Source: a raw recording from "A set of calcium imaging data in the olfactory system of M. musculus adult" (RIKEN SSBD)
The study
In vivo two-photon GCaMP imaging at several stages of the adult mouse olfactory system (sensory neuron cell bodies, their axon terminals in bulb glomeruli, and mitral/tufted cells), comparing activity during nasal airflow and during odors at several dilutions.

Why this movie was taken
It is one of a series of repeated trials at different airflow rates; this is rate 300 (probably mL/min), field anterior2, trial 3. It films olfactory sensory neuron axon terminals in glomeruli; the GCaMP variant is not recorded. Both panels show the same 509 x 509 µm field (1.99 µm per pixel). Left: fluorescence in gray, fixed contrast, lightly smoothed. Right: dF/F against the mean of 0-9 s, 4 µm blur: black no change, red +12%, yellow +32%, white +60% or more, blue -10%, cyan -20%. 104 frames, 0.429 s apart, 3-frame running mean, 0.0 to 44.2 s of a 45 s recording. Stimulus times are not recorded; onset near 13 s is only inferred from other sampled trials, and the end is unknown. No motion or bleaching correction; single sniffs cannot be resolved, and fast flicker or banding may be aliasing. The recording was not chosen for its content and may be uneventful.

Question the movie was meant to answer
Does fluorescence in the sensory axon terminals change during nasal airflow at this rate, and if so, where and when?

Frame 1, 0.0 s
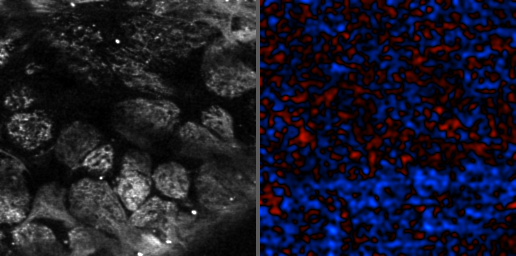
Olfactory sensory neurons have sent their axons from the nose into the bulb, where they end in glomeruli, the rounded, neuropil-filled territories roughly 50-130 µm across seen here. Fine, streaky fibres nearby and between them are probably incoming axon bundles of the nerve layer. From other work, each glomerulus collects axons from neurons expressing one odorant receptor type, and these release glutamate onto mitral, tufted and periglomerular cells. Spikes arriving at the terminals open voltage-gated calcium channels, so GCaMP reports presynaptic calcium, which local GABA and dopamine can damp. Many sensory neurons also respond to airflow itself, with a strength that varies between glomeruli (PMC13116878), probably because pressure engages the same cAMP pathway as odor; this trial asks which glomeruli such flow recruits.

For now the terminals appear to be at rest. The glomeruli already differ in brightness, but this may reflect GCaMP expression, depth or resting calcium, and does not show that the brighter ones are active. The dF/F map is a fine mosaic of small rises and falls that outlines no glomerulus. A slight dip crosses several neighbouring glomeruli and the gaps between them alike, so it more likely comes from breathing-related movement or scan timing than from coordinated loss of terminal calcium.

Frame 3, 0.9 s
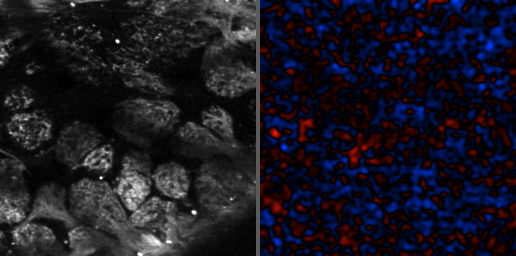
The terminals still appear to be at rest, with no glomerulus showing a calcium rise that fills its outline. The dip that crossed several glomeruli weakens by 0.4 s and has largely broken up by 0.9 s, in the neuropil and the gaps together. That supports the earlier reading of movement or scan timing, since terminals of different receptor types, and the dark tissue between them, would be unlikely to regain calcium in step. The running mean could also stretch one low frame into a gradual recovery like this.

Weak rises of about 10% remain on part of the small, coarsely meshed glomerulus near the centre and at the edges of a similar one to its side. They spill into the gaps or cover only fragments, so a slight tissue shift across bright axon clusters is more likely than presynaptic calcium entry, though sparse spontaneous firing or breathing-driven input cannot be excluded. This is the baseline against which any airflow response must stand out.

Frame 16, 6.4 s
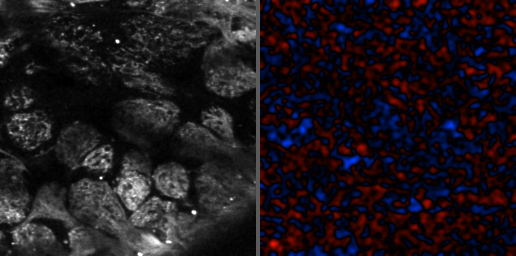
The terminals remain near rest, with no glomerulus entering a sustained calcium rise. The nearest thing to a shared event is a weak increase of roughly 10% around 3.4 s, spanning several of the lower glomeruli together with parts of the gaps between them; it is gone by 4.7 s. Its fairly straight edges cut through glomeruli, so receptor identity does not set its limits. A brief tissue movement caught partway through a scan would probably do this. A breath-driven calcium pulse sampled the same way could too: in other work, many sensory terminals follow respiration, and this frame rate cannot resolve it.

The small, coarsely meshed glomerulus dips at 5.6 s, with a rise along its upper side, and only a fragment of the dip remains at 6.4 s. Opposite signs side by side support the earlier reading of axon clusters shifting slightly, rather than presynaptic inhibition. These fluctuations show how large an airflow response must be, and how closely it must fill a glomerulus, to be convincing.

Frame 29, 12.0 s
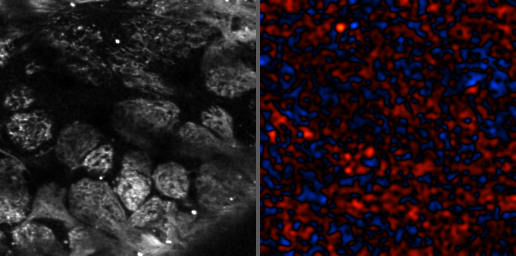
The terminals still appear to be near rest just before the inferred start of airflow, with no glomerulus filling in as a single responding unit. The small, coarsely meshed glomerulus loses signal on one side around 9.4-10.3 s, then gains scattered spots around its margin by 11.2-12.0 s. Axon clusters moving in and out of the focal plane would explain this reversal more simply than presynaptic inhibition followed by calcium entry.

Some deviations last longer. A lower glomerulus carries a patchy rise of 10-15% from 10.3 s, but part of it was already raised at 7.3-8.2 s. The large upper-right glomerulus, cut by the right margin, shows patchy dips from 9.4 s, with a small rise beside one around 11.2 s, suggesting a slight local shift. The broader, faint rise across the lower glomeruli and the gaps at 12.0 s resembles the one at 3.4 s, so breathing-related movement or aliased respiratory input remains likelier than an airflow response.

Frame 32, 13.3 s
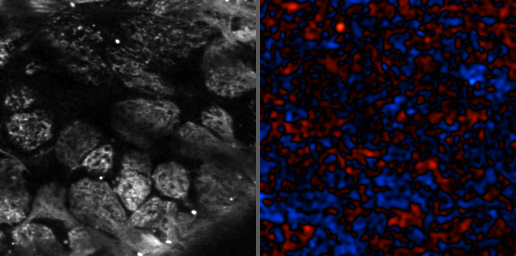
The terminals show no clear airflow response as the inferred onset arrives, since no glomerulus fills in as a unit. Across the lower glomeruli, the faint rise at 12.0 s thins by 12.4 s and gives way to a dip of roughly 10% at 12.9-13.3 s. This dip also crosses the gaps in horizontal bands, so breathing-related movement or aliased respiratory input explains it better than terminals of many receptor types being inhibited together.

One lower glomerulus keeps a patchy rise within the dip, and the round one above it gains signal mainly along its upper edge. Neither fills its outline, so early calcium entry is possible but unproven. The spots around the small, coarsely meshed glomerulus shrink to a fragment, supporting shifting axon clusters.

The dip in the large upper-right glomerulus gathers into a more compact patch. Its persistence since 9.4 s, before the inferred onset, favours a slight local shift, although presynaptic inhibition cannot be excluded.

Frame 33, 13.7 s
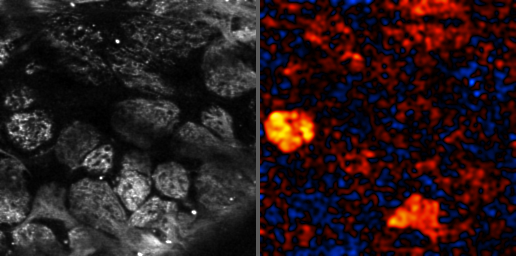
Sensory axon terminals now show the trial's first convincing response: calcium enters two glomeruli together, close to the inferred airflow onset. The round, coarsely meshed glomerulus at the left edge goes from baseline to an average of about 20-25% within one frame, and a lower one reaches about 13-15%, with stronger patches inside each. Both rises follow the glomerular outlines while the adjacent gaps and most neighbours stay at noise level, so tissue movement cannot easily explain them. Spikes from each glomerulus's sensory neurons are probably opening presynaptic calcium channels. Receptor types that differ in airflow sensitivity would explain the selectivity, although trace odor in the air could do the same.

The running mean blurs the exact onset and may understate the jump. The lower glomerulus's patchy rise at 13.3 s could therefore be the start of this response, but its earlier rises remain ambiguous. The small, coarsely meshed glomerulus gains a weak, incomplete ring of about 5%, and the streaky axon fields near the upper edge brighten patchily, most at the edge itself; both are possible weaker recruitment.

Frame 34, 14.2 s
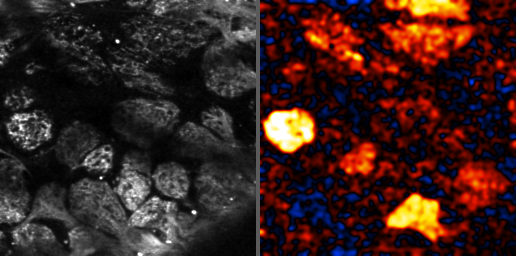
The airflow response is growing and recruiting more terminals, each set to a different level. Average calcium signal in the left-edge glomerulus climbs from about 22% to 50%, with parts already at the 60% ceiling, and in the lower one from about 13% to just over 30%. The small, coarsely meshed glomerulus fills in to about 13-15%, so its incomplete ring at 13.7 s was probably the start of a real response. The meshed axon territories near the upper edge also rise together, most strongly at the edge itself (about 30%), with a dark seam between two of them. The large, dim glomerulus at the lower right gains a weaker, patchy signal.

Several bright neighbours stay near baseline, which argues against movement or a general rise in fluorescence. Receptor types probably differ in sensitivity to airflow, or to trace odor carried in it, though presynaptic inhibition and GCaMP expression could also shape these amplitudes. The running mean can turn an abrupt step into this ramp, so gradual calcium build-up is not established.

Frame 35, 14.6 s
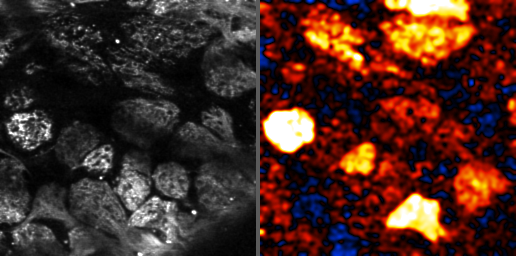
The airflow response is still strengthening, and glomeruli that had joined weakly now resolve as whole units. Calcium in the left-edge terminals reaches or passes the roughly 60% display ceiling across nearly the whole outline, so further growth there is hidden. The lower responder averages about 50%, the small, coarsely meshed glomerulus about 25-30%, and the upper axon territories range from about 20% to over 50% at the edge itself. The large, dim glomerulus at the lower right fills in to about 17-20%.

The broad oval glomerulus near the centre now joins at about 10%, mainly in its brighter, meshed upper part. That part probably holds more labelled sensory axon terminals, though two adjoining glomeruli could look the same.

Several bright neighbours stay near baseline, so recruitment remains selective. Faint dips of a few percent persist in the triangular neuropil and a glomerulus at the lower edge; they are no larger than the fluctuations at rest. The running mean spreads a sudden step over about three frames, so further growth after this would favour real calcium build-up.

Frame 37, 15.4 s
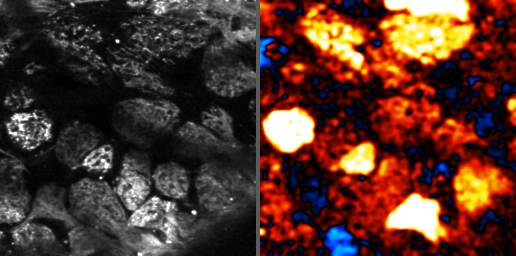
Sensory terminals are still accumulating calcium in most responders, and the growth now outlasts the roughly three frames over which the running mean could spread a step near 13.7 s. The lower responder passes the 60% ceiling across most of its outline by 15.0 s, the small, coarsely meshed glomerulus climbs to about 45%, and the large, dim one to about 27%. The left-edge glomerulus reaches its peak brightness at about 15.4 s in the fluorescence image, which the ceiling does not clip. Continued firing, summation over breaths and slow GCaMP kinetics could all contribute to the rise.

Weaker recruitment is widening. The oval glomerulus gains faint signal in its lower part too, and rises of 10-15% appear in its right-hand neighbour and the bright glomerulus beside the lower responder.

Two glomeruli now lose signal. The one at the lower edge falls to about -13% on average, and one cut by the left margin, further up, to about -10%. Both begin as the others are still rising, and the tissue has moved sideways by only about 0.3 µm or less, so suppression of terminal calcium is more likely than lateral drift; a change of focal depth is not excluded.

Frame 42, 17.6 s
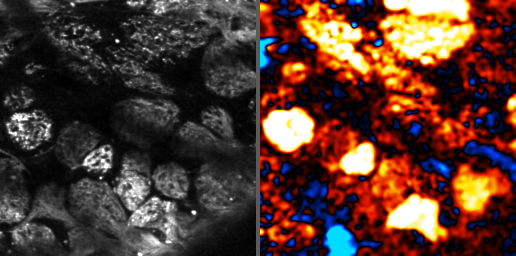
The responding glomeruli now follow different courses. The left-edge responder and the axon territory at the upper edge have begun to decline from their peaks at about 15.4-16 s, and the lower responder sags slightly, although all three still sit mostly above the 60% ceiling. The small, coarsely meshed glomerulus keeps climbing, the remaining upper territories reach their maximum, and the large, dim glomerulus holds near 30%. Adaptation of sensory neurons or presynaptic inhibition could start the early decline, while continued airflow keeps the axons firing.

Weak responses also diverge: the bright glomerulus beside the lower responder grows to about 16-18%, but the oval one's lower part returns to baseline, leaving streaks above. That recruitment was transient or partly movement.

Suppression deepens in two glomeruli. The lower-edge one reaches the map's -20% floor over nearly its whole outline, having lost over a third of its displayed brightness, and the one at the left margin a quarter. The loss is even across the outline, unlike the paired rises and dips of a sideways shift. Reduced firing of these sensory neurons is plausible; GABA-B inhibition acts largely within a glomerulus (PMC7335155), so inhibition spreading from the responders is less likely. Narrow dips along borders at the right suggest tissue shift or vessel changes.

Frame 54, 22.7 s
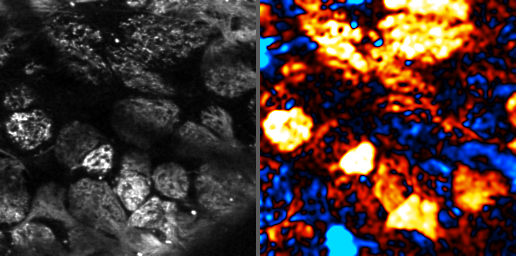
The sensory terminals are still active, but the airflow response is fading at a different rate in each glomerulus. Calcium continues down from its early peak in the left-edge and lower responders, which average about 47% and 42% by 22.7 s, and in the territory at the upper edge. The large, dim glomerulus eases from about 30% to 20%. The other upper territories lose only about a tenth, while the small, coarsely meshed glomerulus is still rising slightly above the ceiling and the bright glomerulus beside the lower responder reaches about 20%.

Such slow, unequal loss fits adaptation in the sensory neurons or presynaptic inhibition by GABA and dopamine better than a simple end to the airflow, and terminals that keep rising show that the drive is still present.

The lower-edge glomerulus deepens to about half its resting brightness and the left-margin one to about -40%, both levelling off. The suppression is sustained like the drive, not mirrored on the fading of any one responder. The tissue shifts sideways by about 1 µm between roughly 16 and 20 s and stays there, which can produce the paired rises and dips along borders; shallow dips also spread through the oval glomerulus's lower part.

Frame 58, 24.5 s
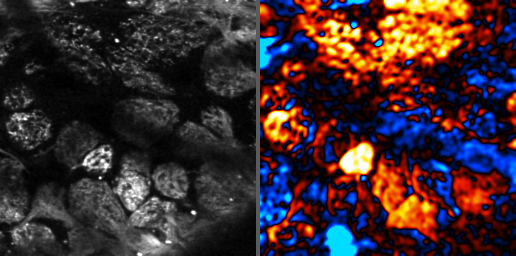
The airflow response is now collapsing in several glomeruli at once, probably because the drive from the nose has stopped or weakened sharply. Terminal calcium slips slowly until about 23.6 s, then falls faster. Over the interval the left-edge glomerulus drops from about 47% to a patchy 16%, the lower responder from 42% to about 21%, and the large, dim one from 20% to about 9%. The upper axon territories also fall by about a third. This shared acceleration, some 10 s after the response began, fits airflow ending near 24 s better than separate adaptation, which may still explain the earlier, unequal fading. The running mean blurs the exact time.

The small, coarsely meshed glomerulus takes part too: it peaks at about 23.2-23.6 s and then loses about a fifth of its rise, most of it hidden by the 60% ceiling. Its share of the fall is much smaller than the left-edge glomerulus's.

The lower-edge and left-margin glomeruli stop deepening near 23-24 s, and the lower-edge one has just begun to brighten, which would fit suppression that depends on the airflow. The map's -20% floor hides this turn. Shallow dips widen across the oval glomerulus and neighbouring gaps.

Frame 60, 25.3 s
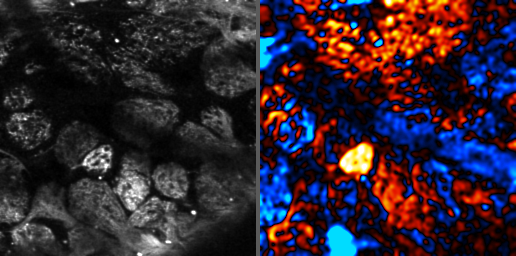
The terminals are still losing calcium quickly, which supports a sharp drop in drive from the nose near 24 s. The left-edge glomerulus, the first strong responder, goes from a patchy 16% to scattered rises and dips around baseline, mostly by 24.9 s. The lower responder keeps its outline until then, and by 25.3 s falls from about 21% to 8-10%, little different from its bright, weakly responding neighbour. The large, dim glomerulus breaks into fragments, and the upper axon territories fall to less than half but stay raised. Once spiking stops, calcium extrusion and GCaMP unbinding could produce a fall this fast.

The small, coarsely meshed glomerulus also drops steadily, from about 51% to 44%, but keeps its whole outline. If GCaMP is similar throughout, indicator decay cannot explain why so much remains; its sensory neurons may keep firing, perhaps on lingering trace odor, or its terminals may clear calcium slowly.

Dips beside rises in the left-edge glomerulus, with an average close to zero, fit shifted axon clusters better than a true undershoot. The lower-edge glomerulus brightens from about -48% to -42% of its resting level, still beyond the map's floor, so its suppression starts to lift as the drive falls.

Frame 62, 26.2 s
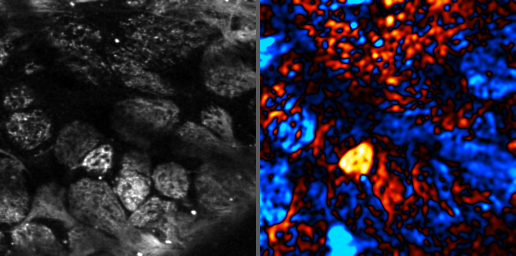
The sensory terminals are finishing their recovery from airflow, with the weaker residual signals now disappearing. The lower responder drops from 8-10% at 25.3 s to scattered fluctuations around baseline by 26.2 s, while its bright neighbour keeps a streaky rise of about 7%. The upper axon territories thin into spots between small dips, and the large, dim glomerulus keeps only fragments. Calcium extrusion and GCaMP unbinding after spiking stops would produce this tail.

The small, coarsely meshed glomerulus still holds its whole outline but keeps falling, to about 36%, so it shares part of the fast recovery while retaining a large residual signal; persistent firing or slow calcium clearance remains possible.

Dips of several percent now fill more of the large glomerulus at the upper right and spread in the left-edge responder, whose average falls clearly below baseline. Post-stimulus suppression of terminal calcium is possible, but the tissue is still displaced sideways by about 1 µm and similar dips cross gaps at the right, so shift probably contributes. The lower-edge glomerulus continues to recover, from about -42% to -35%, although the map's floor still hides it.

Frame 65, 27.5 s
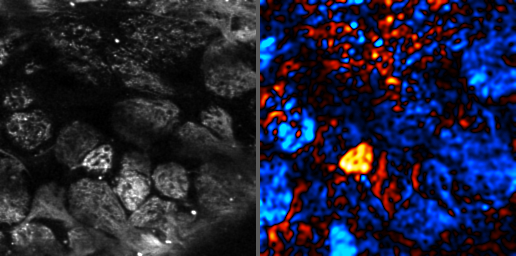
The sensory terminals have mostly finished recovering, while a broad, shallow fall in fluorescence spreads across responders, weakly involved glomeruli and gaps alike. The last fragments of the large, dim glomerulus's rise shrink to specks, the upper axon territories thin further, and the bright glomerulus keeps only narrowing streaks. Residual calcium is probably still being cleared.

The small, coarsely meshed glomerulus remains the exception, although it has now lost over half of its peak rise in about 4 s: it falls to about 29%, flattening by 27.0-27.5 s with its outline intact. A fast component that ended with the airflow and a residual component that outlasts it would give this shape.

Shallow dips now also fill much of the glomerulus just below the bright one and join those at the right. The round glomerulus beside the bright one shows a rise along one side and a dip along the other, the pattern expected from a sideways tissue shift. Movement therefore explains much of this, though not necessarily the deeper fall in the large upper-right glomerulus, which is more even across its outline. The lower-edge glomerulus, by contrast, is recovering quickly: its loss shrinks from about -35% to -23%, and the left-margin one from about -30% to -23%.

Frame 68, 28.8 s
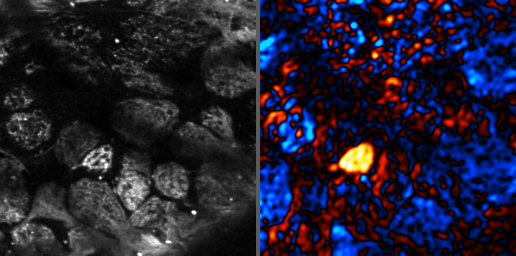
The small, coarsely meshed glomerulus regains calcium after the airflow response has ended: its signal climbs from about 29% at 27.5 s to 41% at 28.8 s across its outline. Weakly labelled and bright neighbours change by only a few percent and the tissue position hardly moves, so movement explains at most part of this. Calcium that only clears slowly would not rise again, so renewed or continued firing of its sensory neurons is now the likelier reason for its persistence, perhaps on lingering odor.

The broad fall in fluorescence is partly reversing, so bleaching, which cannot recover this way, was not its main cause. The shallow dips thin in the oval glomerulus and in the glomeruli and gaps at the right, while weak rises appear in patches at the right. Such a small shared lift across territories of different receptor types fits tissue returning toward its earlier focus, although slow relief from presynaptic inhibition could contribute.

The lower-edge glomerulus has recovered most of its loss, from about -23% to -12%. The other main responders stay near or slightly below baseline, and opposing rises and dips persist within the left-edge one, as expected from displaced axon clusters.

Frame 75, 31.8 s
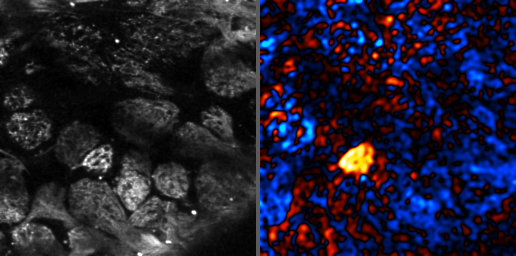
Most sensory terminals are back near baseline, but the small, coarsely meshed glomerulus remains active more than 7 s after drive from the nose apparently fell. Its whole outline stays raised while its level fluctuates: from about 41% near 29 s it drops to about 30% by 30.5 s and returns to about 34% by 31.8 s. Neighbouring glomeruli vary by only a few percent over the same time. Waxing and waning of this size suits sensory neurons that are still firing irregularly, perhaps on lingering trace odor, better than slow calcium clearance alone, although movement in depth could contribute.

The lower-edge glomerulus completes its recovery: its dip thins from about -12% to baseline by about 31.5 s. Its loss has been reversing since about 24 s, when the shared fall in the responders began, so release from an airflow-linked suppression of its sensory input fits. Sideways drift does not, since the tissue is still displaced by nearly 1 µm.

Weak rises at the right fade while dips remain along borders and across the large, dim glomerulus, so the shared lift was only partial. Opposing signs in the left-edge responder still favour displaced axon clusters.

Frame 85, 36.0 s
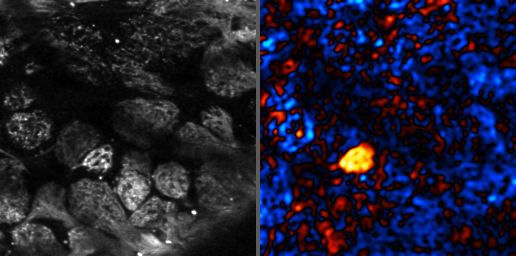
Only the small, coarsely meshed glomerulus remains clearly active, about 12 s after drive from the nose apparently fell. Its terminals hold a raised signal across the whole outline at about 33-35%, rise briefly to nearly 40% around 35 s, then return to about 32% by 36.0 s. Since 25.3 s it has lost only about a quarter of its signal, whereas the left-edge and lower responders returned to baseline within a few seconds. Clearance alone would have to be unusually slow in this one glomerulus and could not produce a second small rise, so continued firing of its sensory neurons, perhaps on lingering odor, remains the better explanation. The rise near 35 s is small enough that movement could contribute.

The round glomerulus to the right of the bright one gains patches of about 10% at 33.9-35.2 s, which thin by 36.0 s. They never fill its outline and match pre-airflow fluctuations, so they are not convincing reactivation. Dips persist along borders at the right and in the left-edge responder, as expected from incompletely reversed tissue shift.

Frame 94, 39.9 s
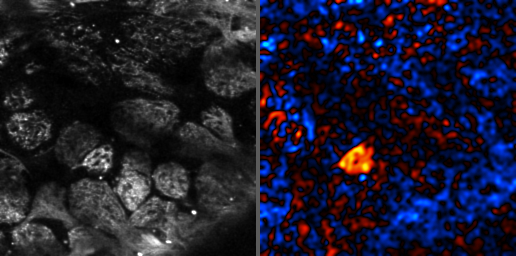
The last active terminals, those of the small, coarsely meshed glomerulus, are now losing calcium more quickly. Their signal holds near 30-32% until about 38.2 s, then falls to an uneven 20% by 39.5 s and stays there at 39.9 s, with a weaker spot inside the outline. A plateau followed by a faster fall suits sensory neurons that were still firing and are now losing their drive, perhaps as lingering odor clears, better than one slow clearance process. A faint rise across the lower glomeruli and gaps strengthens around 37.8 s and fades by 39.5 s, but it amounts to only a few percent, so movement can account for only part of the drop.

No other glomerulus is reactivated. Dips in the left-edge responder and the large upper-right glomerulus thin, while one persists in the glomerulus just below the bright one and spills past its border. These opposing, boundary-crossing changes still favour tissue shift over presynaptic inhibition.

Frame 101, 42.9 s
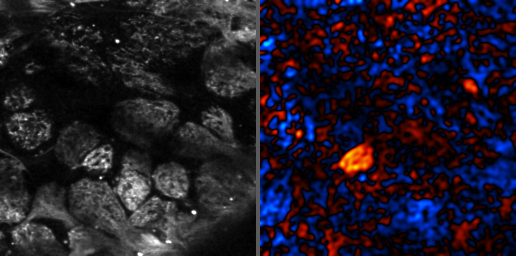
The small, coarsely meshed glomerulus is still the only clearly active one, about 19 s after drive from the nose apparently fell, and its terminals are again losing calcium slowly. Its signal stays at about 20-23% until about 41.2 s, filling in slightly more evenly, then eases to about 18% by 42.9 s while keeping its full outline. The level reached after the drop before 39.5 s is not regained, as it would be if movement had caused most of that drop. Declining input, perhaps from lingering odor, therefore fits, with slow calcium clearance possibly shaping this last, slower part.

No other glomerulus is recruited. A small spot of about 15% appears in the large upper-right glomerulus at 42.5-42.9 s, but it covers a fragment, as a shifted axon cluster would. Opposing changes in the left-edge responder weaken, consistent with the tissue having drifted more than halfway back toward its earlier position.

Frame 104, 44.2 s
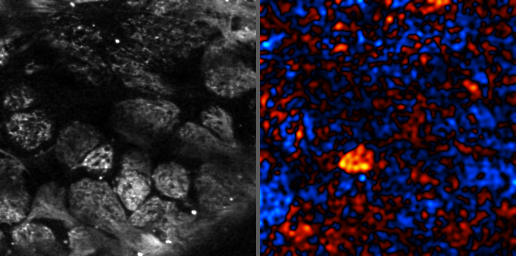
The small, coarsely meshed glomerulus ends the trial still active, some 20 s after drive from the nose apparently fell. Its terminals slip from about 18% to 14%, slightly less evenly, with the lower edge strongest. This last slow decline alone cannot separate fading input, perhaps from lingering odor, from slow calcium clearance, but the earlier rebounds favour input.

No other glomerulus is convincingly recruited. One at the lower edge, beside the triangular neuropil, gains a patchy rise of about 10-15%, but only over part of its outline. The shallow dips elsewhere change by no more than the fluctuations seen at rest.

Overall, terminal calcium does change at this airflow rate: several glomeruli rise from about 13.7 s to different levels while bright neighbours barely respond, two others are suppressed over the same period, and most recover quickly after about 24 s. Receptor-specific sensitivity probably explains the selectivity, although trace odor remains possible.

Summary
Olfactory sensory neurons expressing the same receptor type send their axons to shared glomeruli, where spikes admit calcium and brighten GCaMP. From 0 to 13.3 s the terminals stayed near rest, with only fluctuations that crossed glomerular borders. At 13.7 s calcium rose together in the left-edge glomerulus and a lower one. By 14.6 s the small, coarsely meshed glomerulus, the upper axon territories and the large, dim glomerulus had joined, each at its own level, while several bright neighbours barely changed. From about 15 s two glomeruli, at the lower edge and the left margin, lost signal instead. Receptor types probably differ in sensitivity to airflow.

The left-edge, lower and upper-edge responders peaked at about 15.4-16 s and then faded, as adaptation or presynaptic inhibition could cause, while the small, coarsely meshed glomerulus rose until about 23.5 s. A faster shared fall near 24 s suggests that drive from the nose dropped. Most responders were near baseline by about 26-27 s, and the two suppressed glomeruli began recovering in the same period. The small glomerulus lost over half its rise by 27.5 s, then stayed raised and fluctuating to 44.2 s. Shallow, boundary-crossing rises and dips probably reflect a tissue shift of about 1 µm.

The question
Yes: terminal fluorescence changes, selectively by glomerulus. The movie answers where and when clearly, but attributes the change to airflow only partly. The frame at 13.7 s shows abrupt onset in the left-edge and lower glomeruli, each filling its outline. The frame at 22.7 s shows the wider set, including the upper axon territories, the small, coarsely meshed glomerulus and the large, dim one, together with the suppressed lower-edge glomerulus. The frame at 28.8 s shows recovery in the responders except the small, coarsely meshed glomerulus, which still persists at 44.2 s.

Onset matches the inferred start near 13 s. The three other trials at this rate show the same glomeruli rising near 13.7 s and falling near 24 s, although amplitudes vary, so a chance change in breathing is unlikely; trace odor in the delivered air is not excluded. In two trials at rate 50 the left-edge glomerulus also responded, but lower, and had mostly faded by about 18 s, which suggests that flow rate matters.

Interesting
1. The small, coarsely meshed glomerulus joined weakly, kept climbing, and outlasted the others by about 20 s. It rebounded from about 29% to 41% at 27.5-29 s while its neighbours changed by a few percent, so slow calcium clearance alone is unlikely and continued firing, perhaps on lingering odor, is favoured. The persistence recurs in the other trials at this rate, though in one it nearly ends by 44 s. Filtered air, and brief electrical stimulation of the axons to measure clearance directly, would test this.

2. The lower-edge glomerulus lost about half its resting brightness by 23 s, beyond the map's -20% floor, and recovered from about 24 to 31.5 s; a left-margin glomerulus followed a similar course. The loss was even across the outline, began before the tissue shifted appreciably, and recurred in every other trial examined, including both at rate 50. Suppression of terminal calcium during airflow is therefore likely, with fair confidence, although a repeatable change in focal depth is not excluded. Reduced firing in the nose and presynaptic inhibition both remain possible; GABA-B inhibition is largely confined to its own glomerulus (PMC7335155), which makes spread from the responders less likely. A calcium-insensitive marker, imaging of the cell bodies, and GABA-B and D2 blockers would separate these.

3. Resting brightness did not predict recruitment: the dim upper axon territories rose strongly, while the bright glomerulus beside the lower responder rose only to about 20%. Receptor identity probably matters more than expression, with moderate confidence, since high resting calcium could shrink dF/F. A ratiometric indicator would help.

